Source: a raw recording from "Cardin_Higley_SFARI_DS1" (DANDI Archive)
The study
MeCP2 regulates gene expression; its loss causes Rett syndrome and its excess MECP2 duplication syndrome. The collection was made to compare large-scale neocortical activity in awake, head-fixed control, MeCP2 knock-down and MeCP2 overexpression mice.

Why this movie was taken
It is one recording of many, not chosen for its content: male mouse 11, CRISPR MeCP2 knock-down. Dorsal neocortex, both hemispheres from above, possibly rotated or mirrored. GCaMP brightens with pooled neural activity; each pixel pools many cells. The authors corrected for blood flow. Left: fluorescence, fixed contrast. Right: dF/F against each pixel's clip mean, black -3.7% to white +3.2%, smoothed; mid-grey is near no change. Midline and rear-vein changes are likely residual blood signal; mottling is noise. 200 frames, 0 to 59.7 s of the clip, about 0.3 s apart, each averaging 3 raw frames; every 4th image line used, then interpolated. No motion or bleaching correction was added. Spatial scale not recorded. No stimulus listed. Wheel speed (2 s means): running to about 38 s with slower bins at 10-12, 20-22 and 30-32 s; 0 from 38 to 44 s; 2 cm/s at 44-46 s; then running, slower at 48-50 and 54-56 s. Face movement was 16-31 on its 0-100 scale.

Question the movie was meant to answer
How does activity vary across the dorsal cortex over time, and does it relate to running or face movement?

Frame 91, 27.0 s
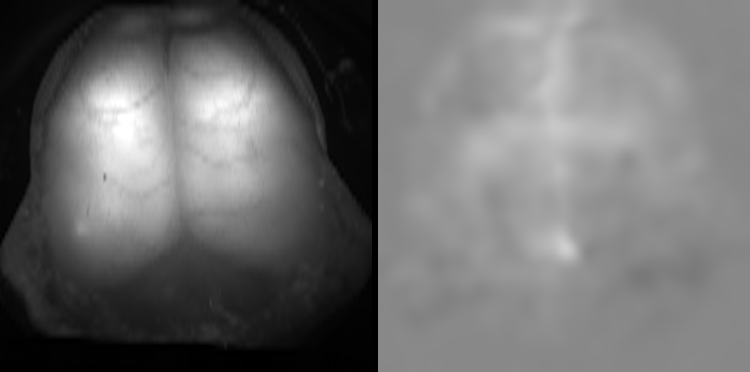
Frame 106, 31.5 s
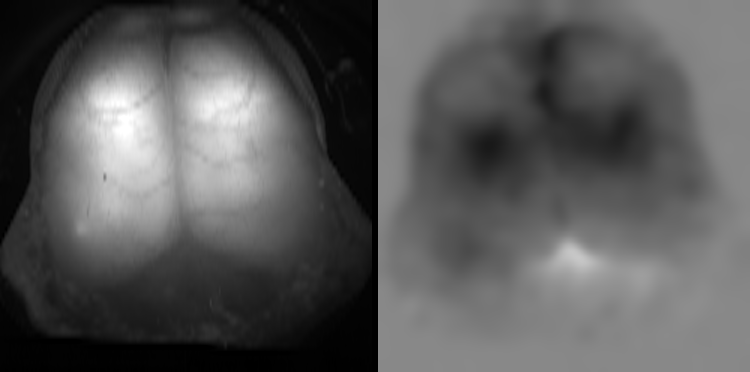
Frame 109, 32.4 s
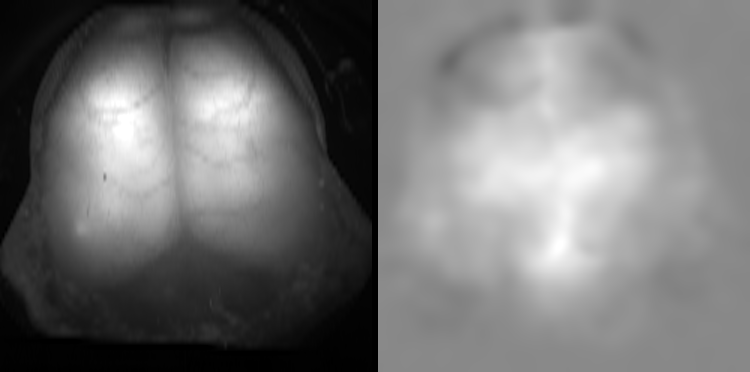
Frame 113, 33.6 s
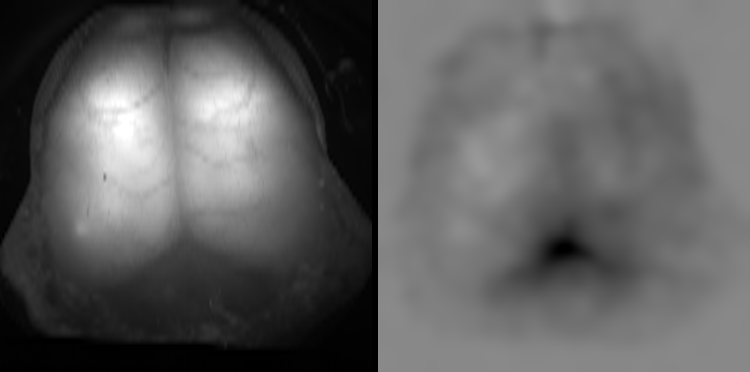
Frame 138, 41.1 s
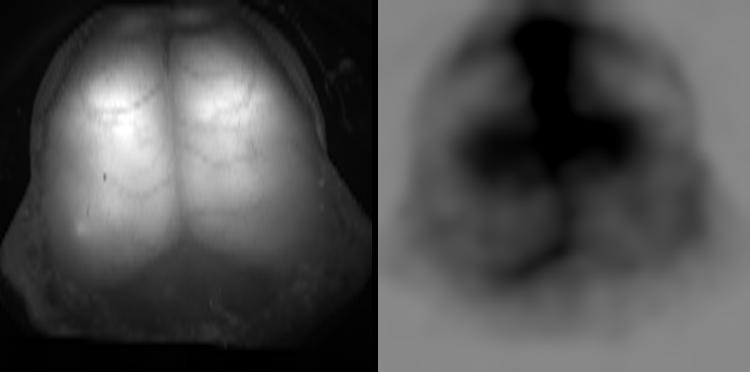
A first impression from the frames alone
Limb cortex swings from a deep paired lull to a strong paired activation in under a second. Frames: the patches go from about -3% (31.8 s) to about +2-2.5% (32.4 s) and about +3% (32.7 s). They rebound again at 55.2-56.1 s, but not after the 57.3-57.6 s lull. The background does not predict such overshoot. Inference: release from inhibition, recovery from a quiet network state, or renewed limb input as the mouse picks up speed. MeCP2 loss is known to affect inhibitory circuits, so rebound gain is a sensible quantity to compare across genotypes, but this one animal shows no genotype effect. The rear vein stands out less at 32.7 s, which supports a neural share; the bright midline probably inflates the medial part.

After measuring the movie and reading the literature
Limb cortex jumps when running resumes
In two MeCP2 knock-down mice with clear stop-and-go running, limb-related cortex went quiet in lulls and rose sharply mainly when running picked up (8 of 10 such lulls, against 0 of 9 without), so the striking swing looks like an ordinary running-restart response whose cause was not tested.

What is untested comes first. The movie has no calcium-insensitive reference channel, wheel speed is available only as 2 s means, and nothing manipulated inhibition or limb input. I can describe what accompanies the swing, not its cause.

The swing is seen. Paired patches where limb sensorimotor cortex should lie fall to about -3% at 31.8 s and reach about +2.9% at 32.7 s, in both panels. Image movement and repeated frames do not explain it. It is the fastest rise in the clip, beyond all but 0.45% of spectrum-matched surrogates, but its height is unexceptional (p=0.19). Averaging three raw frames and spatial smoothing would blur such a swing, not create it. The one-minute excerpt does set the zero line: against the pre-lull level, overshoot is 1.7% at 31.8 s but only 0.24% at 55.2 s, and absent at 57.6 s.

It is not purely local. Frontal and posterior cortex rise about half as much, and the anterior midline, over a large sinus, rises equally with no lag. Removing midline and rear-vein signals leaves about -1.0 to +0.8%. Blood signal and shared cortical activity therefore cannot be excluded as contributors.

The reader offered release from inhibition, recovery from quiet, or renewed limb input as running picks up. The last fits best. In three stop-and-go movies from two knock-down mice, 8 of 10 lulls with a speed-up rebounded above +1%, and 0 of 9 without. Rebound followed speed change (rho 0.83; no circular shift of the wheel record in 3,000 matched it) and not lull depth (rho -0.24). In the same mouse's other clip a start from rest with only a -1.0% trough reached 5.5%, with a similar map (r 0.89).

Evidence against this reading: the 57.6 s lull preceded faster running yet only returned to about baseline. The main movie alone has one lull without a speed-up. When lulls are scaled by each movie's variability, the three movies keep rho 0.75 but only 3 of 6 speed-up lulls pass 1 SD, and all six movies together give rho 0.14. Lulls are not independent, and thresholds were chosen after viewing traces. Running and arousal change together, so either could drive the patches.

Nothing here bears on MeCP2: no control movie was available. The record gives no result. The nearest paper opened, PMC10120783, already maps activation at starting, walking and stopping. What remains new is a pause-and-resume example, of low interest.

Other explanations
1. Rebound gain or release from inhibition set by the lull (about 8%). For: fastest rise follows a deep lull, and at 31.8 s the signal exceeds its pre-lull level by 1.7%. Against: depth does not predict rebound; 0 of 9 lulls without speed-up rebound above +1%; 55.2 s barely exceeds its pre-lull level. Needs interneuron recording or silencing; cannot be run here.
2. Residual blood signal or imperfect correction as main source (about 12%). For: anterior midline moves in step (r 0.90 at zero lag) and takes up most of the swing (82% of variance with the rear vein). Against: paired patches stay distinct, a swing of about 1.8% remains, and the rear vein moves oppositely at 55.2 s (-1.6). Blood signals in PMC5883328 peak 1-2 s after a stimulus. Needs the reference channel.
3. General arousal rather than limb movement (within the main explanation, not separated): posterior and frontal cortex rise about half as much.
4. Image motion, repeated frames, saturation (under 2%).
5. Chance fluctuation (under 3%): rise p=0.0045, but height p=0.19.

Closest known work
Nearest: PMC10120783 (opened by passages). Wide-field GCaMP6f in head-fixed mice in spontaneous and motorised walking. Same: activation changes at start, walk and stop; S1 nodes largest in steady walk; activity below rest during motorised stopping. Differs: Thy1-GCaMP6f mice, effects of speed regressed out, activation falls with speed in spontaneous steady walk, speed-change transitions analysed only on the motorised disk, with activation falling. Left as new: only this pause-and-resume example and the lack of a relation to lull depth in a few lulls.
PMC5883328 (opened by passages): voltage imaging; arousal hyperpolarises somatosensory cortex (barrel), an opposite sign in a different area; gives blood-signal timing.
PMC7213975 (opened by passages): firing-rate modulation at locomotion onset across interneuron-specific MeCP2 mutants, visual cortex.
PMC11785022 (opened by passages): locomotion evokes neural and blood responses in somatosensory cortex; blood measured 1.5-2.5 s after onset.
PMC10410056 (opened by passages): S1 calcium activity in locomotion and ageing; passages returned did not address rebound.

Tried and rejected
Motion, repeated frames and saturation as cause: rejected, with mild clipping. Lull depth as predictor: no relation. Rear-vein regression with lags explains 22% of patch variance and leaves the event; midline plus vein explains 82% and leaves a smaller swing, and may remove real shared neural signal. Pooled six-movie speed-up count dropped as main evidence because it fails after scaling by movie SD. The overshoot at 55.2 s dropped as an overshoot of pre-lull level.

